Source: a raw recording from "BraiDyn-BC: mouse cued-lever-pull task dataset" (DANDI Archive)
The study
Water-restricted, head-fixed mice were imaged across the dorsal cortex over 15 sessions while learning to pull a lever with the right forelimb within 1 s of a tone and hold it for water. The collection was made to relate cortex-wide activity to movement and to behavioural change during learning.

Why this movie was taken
It is one recording of many, not chosen for its content: training day 1, awake female VGluT1-Cre::Ai162 mouse, 193 days old. GCaMP6s in excitatory neurons reports population calcium, not single cells, through intact skull. Left panel: blue-excited fluorescence, fixed contrast. Right panel: blue minus violet dF/F, brighter = more active, against each pixel's 25th percentile in the clip, -6.1% (black) to +35.1% (white); some blood-flow signal remains on vessels. Olfactory bulbs at top, visual cortex at bottom, left hemisphere on the left. Clip 0 to 59.4 s, 199 frames, each averaging 9 raw frames (about 0.3 s), so faster changes are blurred. No scale. Tones (0.2 s) at 3.8, 22.1, 58.1 s, each followed by a successful pull; water at 4.1, 22.3, 58.3 s. Other pulls and licks, mostly together, start near 10.4, 12.8, 15.3, 18.2, 26.8, 28.9, 32.5, 38.4, 41.2, 43, 45.4, 49.5 and 53.2 s.

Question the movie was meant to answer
Where and when does dorsal cortical activity change, if at all, around tones, pulls, licking and water?

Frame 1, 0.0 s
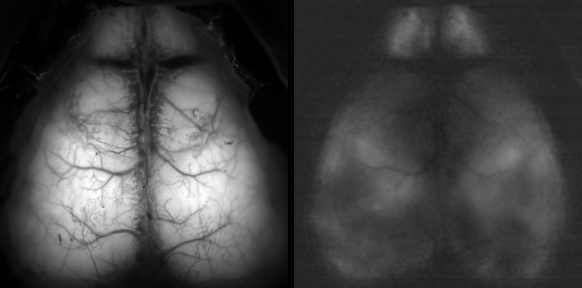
Excitatory neurons across both hemispheres of an awake mouse carry GCaMP6s, so each patch of cortex reports the pooled calcium of many cells, including dendrites and axons, mostly from the upper layers. The fluorescence view shows the olfactory bulbs in front, then frontal and motor cortex, somatosensory cortex to the side and behind, and retrosplenial and visual cortex at the back, under vessels that darken the signal by absorbing light. In this task, sound must be turned into a right forelimb pull, and licking collects the water. From other work, forelimb commands rely strongly on left motor cortex, while limb, mouth and whisker feedback reaches somatosensory cortex, and movement and arousal also raise activity widely. On day 1 the tone probably has little learned meaning, so the test is whether activity follows tone, movement or reward.

Now, 3.8 s before the first tone, the cortex is fairly quiet but not silent. Paired patches in somatosensory cortex, probably forelimb and trunk areas, are the most active places at about 12%, with the lateral margins near 7%, while midline frontal, retrosplenial and most visual cortex stay low. The near symmetry fits spontaneous activity coupled across the hemispheres, or small body movements. The olfactory bulbs are also clearly active, at about 6–8%, possibly driven by sniffing.

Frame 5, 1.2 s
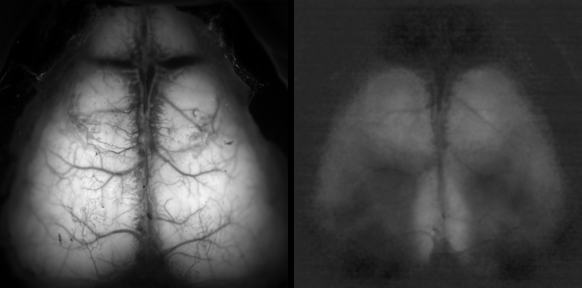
Cortical excitatory neurons switch from one spontaneous pattern to another, with no tone, recorded pull or lick to trigger it. Over the first 0.9 s the paired somatosensory and lateral patches fade, and posterior visual cortex sinks below its resting level. This gradual fall fits falling firing plus the slow decay of GCaMP6s. Then, within about one 0.3 s frame, retrosplenial cortex and the frontal and motor areas of both hemispheres rise together, retrosplenial most strongly, while parietal and visual cortex stay low.

Such a fast, symmetrical onset points to synchronous recruitment, probably through callosal links, frontal–retrosplenial connections or shared thalamic input. In other mouse recordings these areas often co-activate spontaneously; an arousal shift or an unrecorded body or whisker movement could also do it. The olfactory bulbs lose their signal and drop below baseline as the cortex rises, perhaps because sniffing changed. Motor cortex can therefore become active without a recorded pull, which matters when judging later trials.

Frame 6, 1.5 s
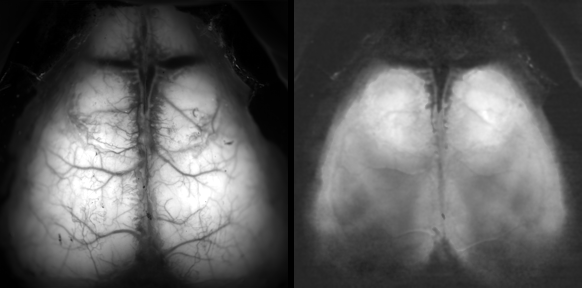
Excitatory neurons in frontal and motor cortex of both hemispheres now fire in a strong, near-synchronous burst, and the activity leader shifts forward: retrosplenial cortex was strongest 0.3 s ago and rises only from about 12% to 17%, while the frontal signal climbs from roughly 10% to 25–30%. Such a steep rise in one frame needs many cells spiking together, with GCaMP6s still accumulating calcium signal from the onset. Each hemisphere is strongest in an anterior and a more posterior patch, probably secondary and primary motor cortex, though a vessel between them exaggerates the split.

Forelimb cortex and the lateral margins, probably mouth and whisker somatosensory cortex, join at about 20%; hindlimb/trunk and parietal cortex follow at about 12% and posterior visual cortex stays low. The load sensor registered little body movement over these 2 s, about 0.4 of the session average, so a large body movement is unlikely; a small face movement, an arousal shift or an internal event all remain possible. Brain motion is slight, and the non-calcium part, inferred by comparing the two views, is only about 2 points. The tone is still over 2 s away, so motor cortex needs no cue or recorded pull to become strongly active.

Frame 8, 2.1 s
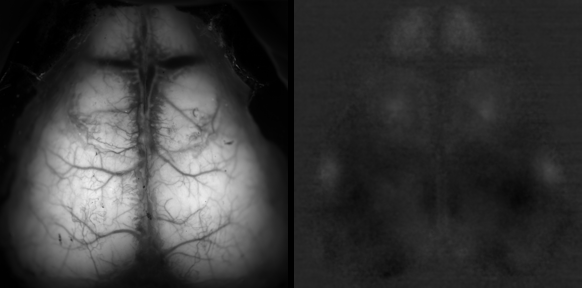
The frontal and motor burst ends as abruptly as it began: excitatory neurons in both hemispheres stop firing together, and the signal drops from about 25–30% to roughly 10% in 0.3 s, then close to baseline 0.3 s later. It halves in roughly 0.2 s, faster than typical for GCaMP6s in transgenic mouse cortex, where mean half-decay was 0.36–0.65 s (PMC4177405), so firing probably stopped almost completely. Motion and blood flow contributed only about 2 points at the peak and cannot explain the fall.

Retrosplenial and parietal cortex sink slightly below baseline. Recruited inhibition or loss of shared thalamic drive could produce such a dip, as could imperfectly corrected blood absorption. Activity remains in small paired spots in motor cortex and at the lateral margins, probably face or whisker somatosensory cortex, which fits a lingering face movement.

The olfactory bulbs return above baseline as the cortex falls, again opposite to it. With no recorded pull or lick and little body movement, a small face movement, an arousal event or an interictal-like burst all remain possible. Such bursts in some GCaMP6 lines are brief, symmetrical and strongest in anterolateral cortex (PMC5604087), as here, but that survey saw none in VGluT1-Cre;Ai95 mice and did not list Ai162.

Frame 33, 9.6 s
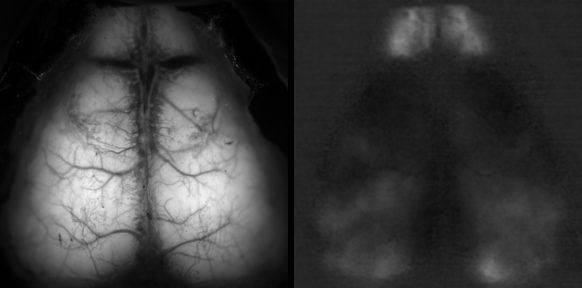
Excitatory neurons first fall quiet together, then are recruited across both hemispheres by the first rewarded trial. At 2.4–2.7 s nearly all cortex sinks 4–6% below baseline, reaching the bottom of the scale in many places. Inhibition or lost drive after the burst could do this, as could slow blood absorption. Retrosplenial and right visual cortex recover first, to about 5–7% by 3.9 s, around the tone.

At 4.2 s, as pulling and licking begin, forelimb, retrosplenial and right visual cortex jump to about 12%, while medial frontal cortex lags near 5%. Tone, pull and water fall within about 0.3 s, so their contributions cannot be separated. The near symmetry argues against a purely left-hemisphere forelimb command. The midline sinus brightens sharply, so reduced absorption by blood probably adds to this onset.

Activity then concentrates in paired limb/trunk bands. It dips to about 10% at 6.6–6.9 s and climbs again, to about 20% in forelimb cortex at 8.1 s, too late for GCaMP6s decay alone. Pulling was recorded until 8.7 s and licking until 8.1 s, so continuing movement and its feedback are the likely drive. By 9.6 s these areas are near baseline, leaving small posterior visual patches.

The olfactory bulbs rise to about 15% with the limb bands and are still high at 9.6 s, so their earlier opposition to cortex was not a fixed rule.

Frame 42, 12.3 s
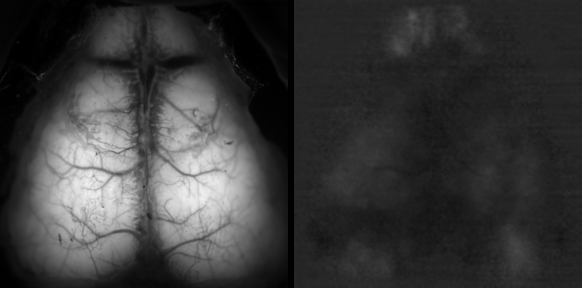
Excitatory neurons across both hemispheres are recruited by a pull and lick near 10.4 s that had neither tone nor water, so movement and accompanying arousal can engage much of cortex without cue or reward. Just beforehand, the lateral margins, probably mouth and whisker somatosensory cortex, dip below baseline, as they did before the first tone; suppression before movement is possible, but two cases could be coincidence.

Activity spreads by 10.5 s, when the brain hardly moves but the midline sinus brightens, so reduced blood absorption probably adds to that frame. By 10.8 s it reaches roughly 10% in paired parietal or posterior somatosensory patches and right posterior visual cortex, where the left reaches only about 3%, while midline cortex responds less. This posterior emphasis fits limb and body feedback. The right hemisphere is more broadly active, averaging about 6% against 4%, not what a left-dominated forelimb command would predict.

The signal fades over about 1.5 s, compatible with falling firing and GCaMP6s decay. By 12.3 s only faint somatosensory and visual patches remain. The olfactory bulbs brighten again at 11.4 s, then weaken, perhaps with sniffing.

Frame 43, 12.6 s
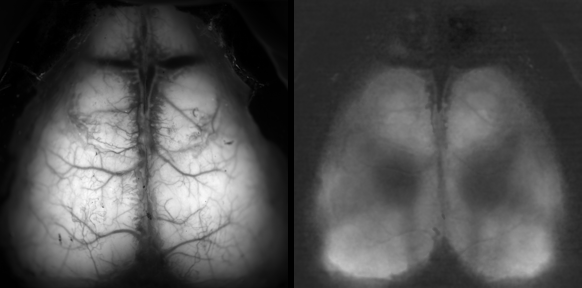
Excitatory neurons across both hemispheres switch on together within one 0.3 s frame, around the start of the pull and lick near 12.8 s. Posterior visual cortex leads at roughly 20%, frontal and motor cortex reach about 15%, and retrosplenial cortex and the lateral margins rise less. The paired limb and trunk somatosensory and adjoining parietal areas stay near baseline, almost the reverse of the 10.8 s pattern.

Limb feedback is therefore unlikely to drive this onset. A shared arousal signal, movement preparation or a spontaneous burst could, and 0.3 s averaging cannot show whether activity precedes the pull. The visual response may reflect arousal or movement input, or something seen. The near symmetry again argues against a purely left-sided forelimb command.

Frontal–retrosplenial recruitment with falling olfactory bulb signal resembles the unprompted 1.2 s event, but visual cortex now joins. The lateral margins show no clear preceding dip, weakening the idea of suppression before movement.

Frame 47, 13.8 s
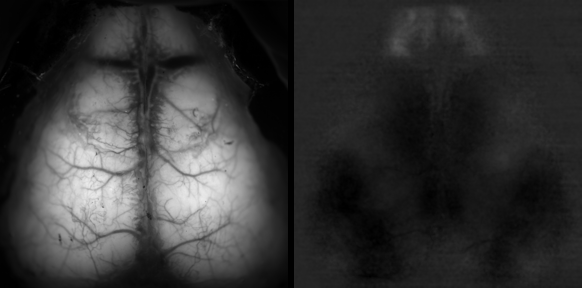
Excitatory neurons carry the burst to a brief peak and then stop firing together, so cortex goes from widespread activity to below baseline in about 0.9 s. At 12.9 s, just after the pull and lick begin, posterolateral visual cortex reaches roughly 30–35%. The brain shifts slightly in that frame, but the non-calcium part in visual cortex is only about 1 point, so the peak is nearly all calcium. By 13.2 s frontal and visual activity has fallen to 10% or less. This outpaces typical GCaMP6s decay, so the neurons probably stopped firing almost at once.

The limb and trunk somatosensory and parietal areas, left out at onset, reach about 7–9% and forelimb cortex holds about 5% through 13.5 s as the rest fades. This could be body feedback. It is nearly as high as after the 10.4 s pull but is gone by 13.8 s, whereas the earlier response lingered over a second, so similar recorded actions need not recruit the same time course.

By 13.8 s medial frontal, retrosplenial, lateral somatosensory and adjoining visual cortex sit below baseline, from recruited inhibition, lost shared drive or residual blood absorption. The olfactory bulbs brighten modestly as cortex falls, as after the 1.2–1.5 s burst, perhaps with resumed sniffing.

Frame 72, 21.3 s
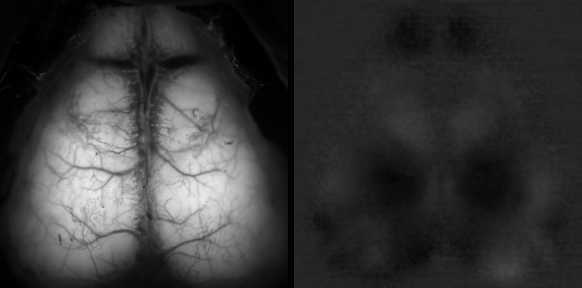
Excitatory networks alternate between two states, one before pulls and one after them. At 15.0 s, about 0.3 s before a pull and lick, medial frontal–motor and retrosplenial cortex are active together while limb/trunk somatosensory cortex stays low and posterior visual cortex sinks to about 5% below baseline. With the pull, lateral frontal, retrosplenial and limb/trunk cortex rise to about 10–14% at 15.6 s, partly through reduced blood absorption, since the sinus brightens too; by 16.2 s a weak somatosensory–parietal pattern is left. The cycle repeats around the 18.2 s pull: a weaker medial pattern from 17.4 to 18.0 s, then at 18.9 s roughly 10–15% across lateral frontal and somatosensory cortex of both hemispheres, fitting movement, body feedback and arousal. This fades by 20.1 s.

The medial pattern could be preparation, but it also arose at 1.2 s without a recorded pull; in other work, these areas form a resting network that often opposes somatosensory cortex. By 21.3 s it returns faintly, with limb/trunk areas below baseline, 0.8 s before the tone, so the next trial starts from an already structured state.

The olfactory bulbs are low in each medial state and rise to about 5% at 16.2 and 19.5–19.8 s, after the limb areas have peaked, so they oppose this network rather than cortex as a whole, perhaps through sniffing or arousal.

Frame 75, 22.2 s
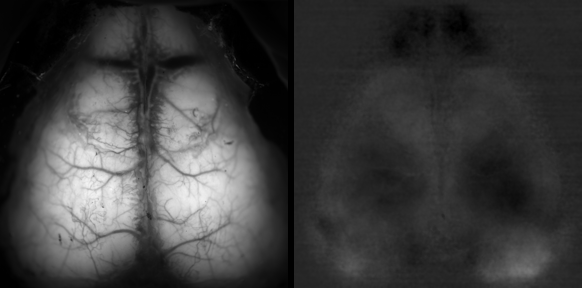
Excitatory neurons in posterior visual cortex are the first to respond clearly around the second rewarded trial, while frontal and motor cortex barely change. Before the tone, the medial frontal–retrosplenial pattern strengthens slightly at 21.6 s and then fades by 21.9 s, so it does not build steadily into the pull as preparation might. At 22.2 s, right posterior visual cortex reaches roughly 7–10%, the left less, with only a few percent across frontal cortex and the lateral margins. Limb and trunk somatosensory cortex stays below baseline, lower on the right, so strong limb feedback has not arrived or has not yet built up in GCaMP6s.

This resembles the visual lead at 12.6 s, which had no tone. A faint right visual patch was already present at 21.3 and 21.9 s, so the tone did not start it, though tone, arousal, movement or something seen could have boosted it. Left motor cortex shows no clear lead. The olfactory bulbs, lowest at 21.9 s, are still below baseline but beginning to recover, again low while the limb/trunk areas are low.

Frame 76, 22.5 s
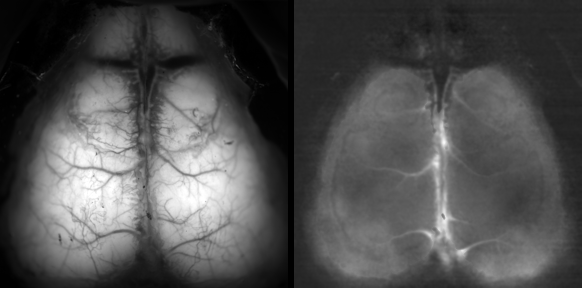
Excitatory neurons across both hemispheres join in within one 0.3 s frame, just after the tone, pull and water. Frontal–motor and retrosplenial cortex and the lateral margins, probably mouth and whisker areas, climb from a few percent to roughly 10%, and left visual cortex catches up with the right at about 13%. Limb and trunk somatosensory cortex rises just as fast, from below baseline to 7–10%; a lateral somatosensory zone on the right, probably barrel cortex, stays lowest at about 5%. Licking, movement and arousal together fit this better than a left forelimb command, although water arrived at almost the same moment.

Part of the rise is probably not neuronal. The midline sinus and its feeding veins brighten most, too quickly for blood flow driven by this activity, and comparing the two views shows a non-calcium rise of about 4 points across cortex and about 10 in the sinus, while the brain moves very little. Less light is therefore being absorbed by blood, opposite to venous engorgement. Intracranial pressure rises with body movement in mice (PMC8802326) and might briefly squeeze the veins, but that is a guess. The regional differences are safer evidence than the overall height. The olfactory bulbs recover from their dip, now rising with cortex.

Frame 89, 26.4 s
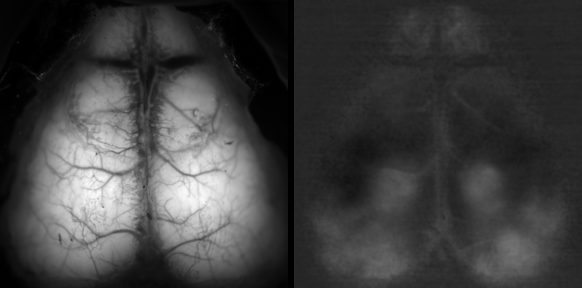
Excitatory neurons in somatosensory cortex now respond more strongly on the left, the first clear bias toward the hemisphere opposite the pulling limb, but only in a medial patch, probably hindlimb/trunk. As the midline sinus loses its brightness, this patch climbs from among the quietest areas to 17% at 23.1 s and about 22% at 24.0 s, against 14% on the right. The more lateral patch, probably forelimb, is equal on both sides at about 14–17%. With pulling and licking recorded until 23.7 s, posture or hindlimb feedback fits better than a right forelimb command. The bias outlasts the sinus brightening, so a vessel does not explain it.

Visual cortex is just as active on both sides, about 14–19% from 22.8 to 24.0 s, and peaks again near 18% at 24.9 s; arousal, eye movement or something seen could drive it.

By 24.6 s frontal cortex is fading and the right somatosensory band has caught up, suggesting bilateral body movement or callosal spread. The olfactory bulbs surge at 23.7–24.6 s, perhaps with sniffing after the water.

Activity then contracts to paired parietal and visual patches, while lateral somatosensory cortex falls slightly below baseline by 25.8 s. This persists at 26.4 s, shortly before the next pull, without a strong medial frontal–retrosplenial pattern, so that state does not precede every pull.

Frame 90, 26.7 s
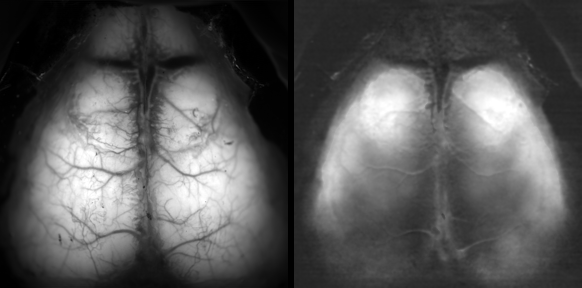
Excitatory neurons in anterolateral frontal and motor cortex of both hemispheres fire in a near-synchronous burst around the pull near 26.8 s, rising from near baseline to roughly 30–35% within one frame. The lateral margins, probably mouth and whisker somatosensory cortex, join at about 25% and forelimb cortex at about 20%, while medial frontal cortex reaches 15%, hindlimb/trunk and parietal cortex 11%, and posterior visual cortex hardly changes. Tongue and face control could produce this pattern, since anterolateral motor cortex is known to drive licking in mice, and lick contacts follow from 27.0 s. Left motor cortex shows no advantage, so a right-forelimb command cannot explain it alone.

The closest match is the 1.5 s burst, almost the same map but with no recorded pull, so shared arousal or an interictal-like event remains possible. Unlike that burst, no retrosplenial lead is visible, and unlike 12.6 and 22.2 s, visual cortex does not lead. Averaging hides whether firing precedes the pull. The brain shifts slightly, but motion and blood flow account for only about 2 of the 35 points. The olfactory bulbs stay near 2–3%, so this burst does not suppress them.

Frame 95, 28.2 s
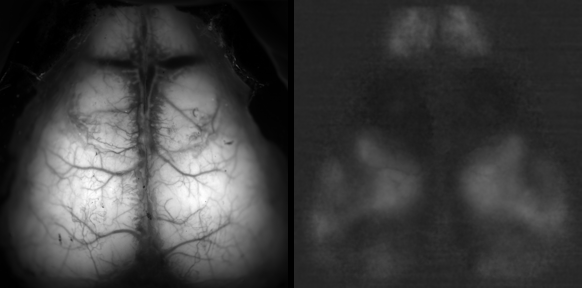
Excitatory neurons pass from the frontal burst to a posterior somatosensory–parietal pattern, repeating the medial/frontal-to-limb sequence seen around earlier pulls. Frontal and motor signal falls to roughly 20% at 27.0 s and 8–10% at 27.3 s, reaching baseline by 27.9 s. It halves in about 0.4 s, within the usual range for GCaMP6s, so most of the firing has stopped and the indicator is simply decaying.

Meanwhile, hindlimb/trunk and adjoining parietal cortex climbs from 11% to about 15% by 27.3–27.6 s, while frontal cortex is still falling, so it is newly recruited. Forelimb cortex instead peaked with the burst near 20% and fades more slowly, holding about 15% at 27.6 s. Pulling was recorded until 27.7 s and licking until 29.1 s, so feedback from continuing forelimb and body movement, or activity relayed from motor cortex, fits. Near symmetry favours whole-body movement; the left bias after the second reward does not return.

By 28.2 s the bands have faded to roughly 5–9%, visual cortex is weak and frontal cortex lies slightly below baseline. A quieter zone lateral to the bands, probably whisker barrel cortex, argues against uniform arousal. The olfactory bulbs rise from 27.6 s, after the limb bands peak.

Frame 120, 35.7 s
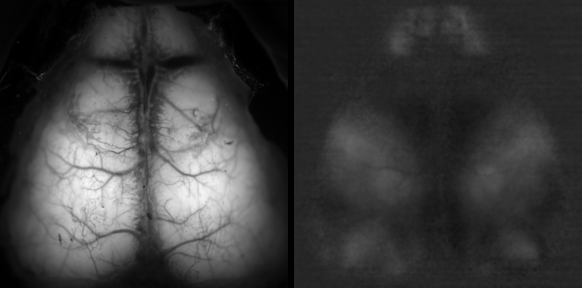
Excitatory networks again pass from a medial/visual state before a pull to a somatosensory one after it, here without tone or water. After the 28.9 s pull, cortex is only mildly and diffusely active at 29.4 s. By 30.3–30.6 s right lateral somatosensory cortex sinks below baseline, while the left barrel region, left visual cortex and medial frontal areas stay active.

At 31.5–31.8 s, about 0.7 s before the next pull, right posterior visual cortex reaches roughly 15% and the left about 7%, so feedback from that pull cannot be the cause. The asymmetry argues against uniform arousal alone; an eye movement, something seen or spontaneous firing could contribute.

With the pull the sinus flashes at 32.7 s, so reduced blood absorption adds to that frame. By 33.3 s the sinus has faded and both hemispheres are broadly active at roughly 10–20%, highest in forelimb cortex, somewhat more on the right. The limb bands dip at 33.9 s and then strengthen again to about 15% by 35.1 s, which GCaMP6s decay cannot do. Pulling lasted until 34.6 s and body movement stayed near average, so renewed feedback is likely. At 35.7 s, weaker bands remain while midline cortex falls below baseline. The olfactory bulbs dip at 30.9–31.5 s and rebound by 33.3 s, again opposing the medial state.

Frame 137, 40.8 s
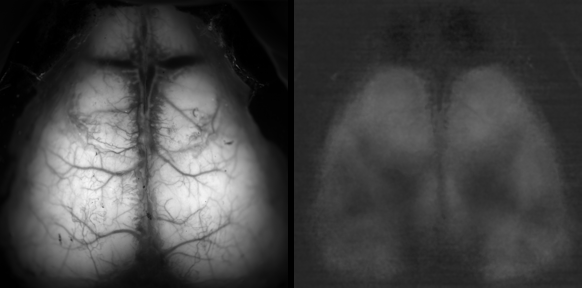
Excitatory networks run through the medial-to-somatosensory cycle again around the untoned, unrewarded pull near 38.4 s, then begin another. By 36.6 s the somatosensory bands have faded, leaving a weak trace on the right, and the right visual cortex and olfactory bulbs are below baseline. The bulbs are already low before medial frontal and retrosplenial cortex rise, to roughly 10% at 37.5 s and 12–13% medially by 38.1 s. Here their fall is not simply a consequence of that activity; a change in breathing or arousal could come first.

At 38.4 s medial frontal and retrosplenial cortex still lead at about 12%, while frontal and limb areas rise to about 9%. The sinus and veins brighten although the brain does not move, so reduced blood absorption contributes. At 38.7 s lateral frontal and limb/trunk cortex overtake them at about 14%, and by 39.0 s the limb bands remain at 11–15% as medial frontal cortex drops to 4%, fitting bilateral body feedback.

The bands fade by 39.9 s as the bulbs rebound. After a brief dip below baseline at 40.5 s, frontal–motor cortex is active again by 40.8 s, 0.4 s before the next pull, with weaker retrosplenial and lateral signal. This recurrence fits preparation or a spontaneous state that favours movement, though not every pull shows it.

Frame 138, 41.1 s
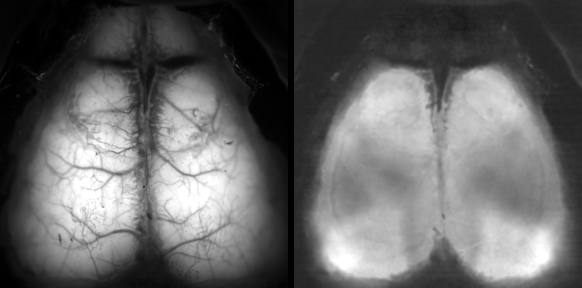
Excitatory neurons across both hemispheres fire in the most widespread burst so far, within one frame around the untoned, unrewarded pull and lick near 41.2 s. Averaged over cortex it reaches about 20%, against 15% in the 1.5 s burst. Frontal and motor cortex climb from under 10% to roughly 25–30%, retrosplenial cortex reaches about 20%, and posterolateral visual cortex, only weakly active 0.3 s earlier, overtakes them and reaches the top of the scale on both sides. Limb/trunk and probably barrel somatosensory cortex rise least, to about 15–18%, so the burst builds on the preceding medial pattern and limb feedback is unlikely to start it.

Its map closely repeats 12.6–12.9 s. Shared arousal or thalamic drive at movement onset, or an interictal-like event, could recruit so much cortex at once; left motor cortex again shows no advantage. The load sensor registered little movement over these 2 s, about 0.3 of the session average, so the strong firing does not reflect vigorous body movement. The fluorescence itself brightens, the olfactory bulbs only return to about baseline, the brain stays still, and the non-calcium part is only about 2 points, so the height is nearly all neuronal calcium.

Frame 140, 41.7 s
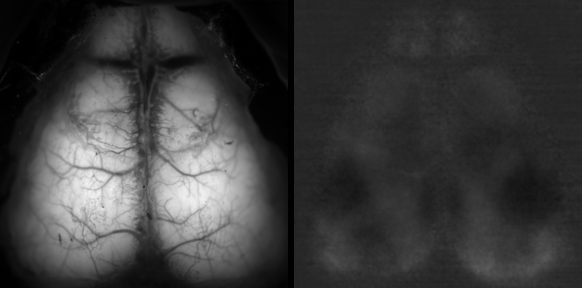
Excitatory neurons stop firing together almost as soon as the burst peaks: frontal and visual signal drops from about 25–35% to roughly 10–15% by 41.4 s, and most cortex is near baseline by 41.7 s. The signal halves in about 0.3 s, at the fast end for GCaMP6s, so firing must have ceased nearly at once; changes in blood absorption account for only about 3 points of the loss, and the brain did not move.

Lateral somatosensory cortex, probably barrel cortex, rose least yet falls below baseline, more widely on the right, and posterior retrosplenial cortex dips slightly. Recruited inhibition or lost thalamic drive could silence these cells; residual blood absorption remains possible. Only weak posterior visual activity outlasts the burst.

No strong limb/trunk band follows within 0.5 s of the pull, unlike after 26.8 and 38.4 s. The sequence is therefore not obligatory, and the closer match is the collapse at 13.2–13.8 s. The olfactory bulbs recover slightly as cortex falls, as then. This brevity keeps both a synchronized arousal burst and an interictal-like event possible.

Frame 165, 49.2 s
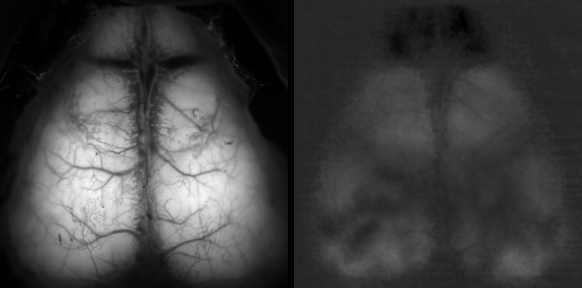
Excitatory neurons in frontal and motor cortex fire three more bursts in this stretch, two around pulls and one without. At 42.9 s, around the pull near 43 s and within 2 s of the last burst, bilateral anterolateral frontal cortex reaches the top of the scale and the lateral margins join, while posterior visual cortex falls below baseline. This resembles 26.7 s rather than 41.1 s, so visual cortex need not join. By 43.5–44.1 s activity has shifted to somatosensory cortex, slightly stronger on the left at the end, consistent with body feedback.

At 45.3 s, around the 45.4 s pull, frontal cortex bursts again to about 23%, but unusually one-sided further back: right visual and barrel cortex reach about 20% while the left stay near 5%. This is the same side as the pulling limb, so it does not fit a simple forelimb command. Limb/trunk bands follow by 45.9 s, and by 46.8 s frontal cortex and the lateral margins lie below baseline.

The olfactory bulbs fall by 47.7–48.0 s. At 48.6 s frontal cortex reaches about 19% on both sides with no recorded pull or lick, 0.9 s before the next one. By 49.2 s medial frontal–motor and patchy visual areas remain modestly active, just before another pull. Preparation, arousal or an interictal-like event could produce this.

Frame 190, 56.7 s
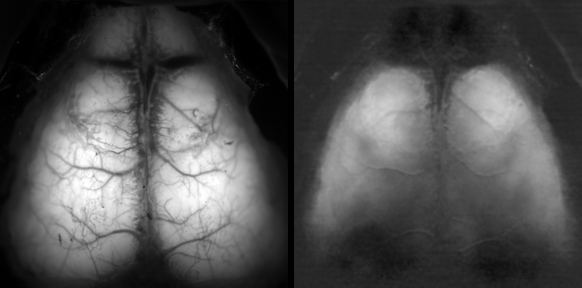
Excitatory neurons in frontal and motor cortex are in another strong bilateral burst, at roughly 25%, with no recorded pull or lick and 1.4 s before the next tone. The lateral margins join while posterior visual cortex stays at or below baseline and the olfactory bulbs are low. Its map closely matches 1.5 and 26.7 s, so the pattern needs neither licking nor a pull. The load sensor registers very little movement from 56 to 58 s, about 0.2 of the session average, so a large body movement is unlikely; a small face movement, shared arousal or an interictal-like event remains possible. The brain shifts only slightly.

Before it, the medial-to-somatosensory cycle ran twice. After the 49.5 s pull, limb/trunk and visual cortex reached about 12% at 49.8–50.1 s. At 52.5 s, 0.7 s before the next pull, posterior visual cortex reached about 16% on the left and 23% on the right, with retrosplenial cortex at 11% and medial frontal at 7%, while limb/trunk areas and bulbs were low; the visual signal began on the left 0.3 s earlier. With the pull the sinus flashed at 53.4 s, and by 54.3 s limb/trunk bands led, fitting bilateral body feedback, while the bulbs rebounded.

By 55.5 s nearly all cortex lay below baseline, so the burst did not grow out of lingering activity; inhibition, reduced drive or blood absorption could explain this trough.

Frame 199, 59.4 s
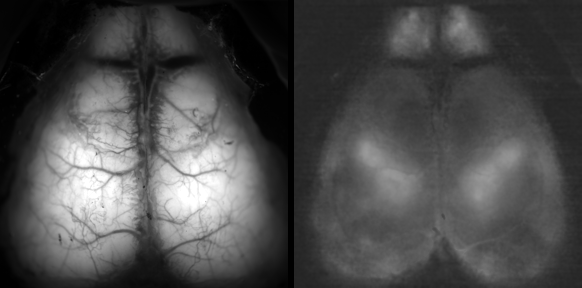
Excitatory neurons in frontal and motor cortex finish their unprompted burst before the third rewarded trial, and the pull itself recruits no comparable burst. Anterolateral frontal cortex reaches the top of the scale at 57.0 s, with forelimb cortex and the lateral margins near 25%, then falls to about 5% by 57.6 s and baseline by 57.9 s. Around the tone, frontal cortex sits at baseline, while forelimb and lateral somatosensory cortex dip a few percent below it, perhaps through lingering inhibition or residual blood absorption. A successful pull therefore does not need the large synchronous frontal event.

At 58.5 s retrosplenial and hindlimb/trunk cortex reach about 13% and lateral frontal cortex 10%, while the midline sinus brightens sharply, as in the second rewarded trial, so reduced blood absorption probably contributes. Medial motor cortex stays low, and so does visual cortex, unlike the second trial. Limb/trunk bands then strengthen to roughly 15–17% on both sides by 58.8–59.4 s as the sinus fades, with pulling and licking still recorded. This bilateral pattern fits body feedback, and the earlier left bias is not reproduced.

The olfactory bulbs recover before the tone and show no dip with this pull, so the medial state does not precede it. No separate tone or water response can be resolved.

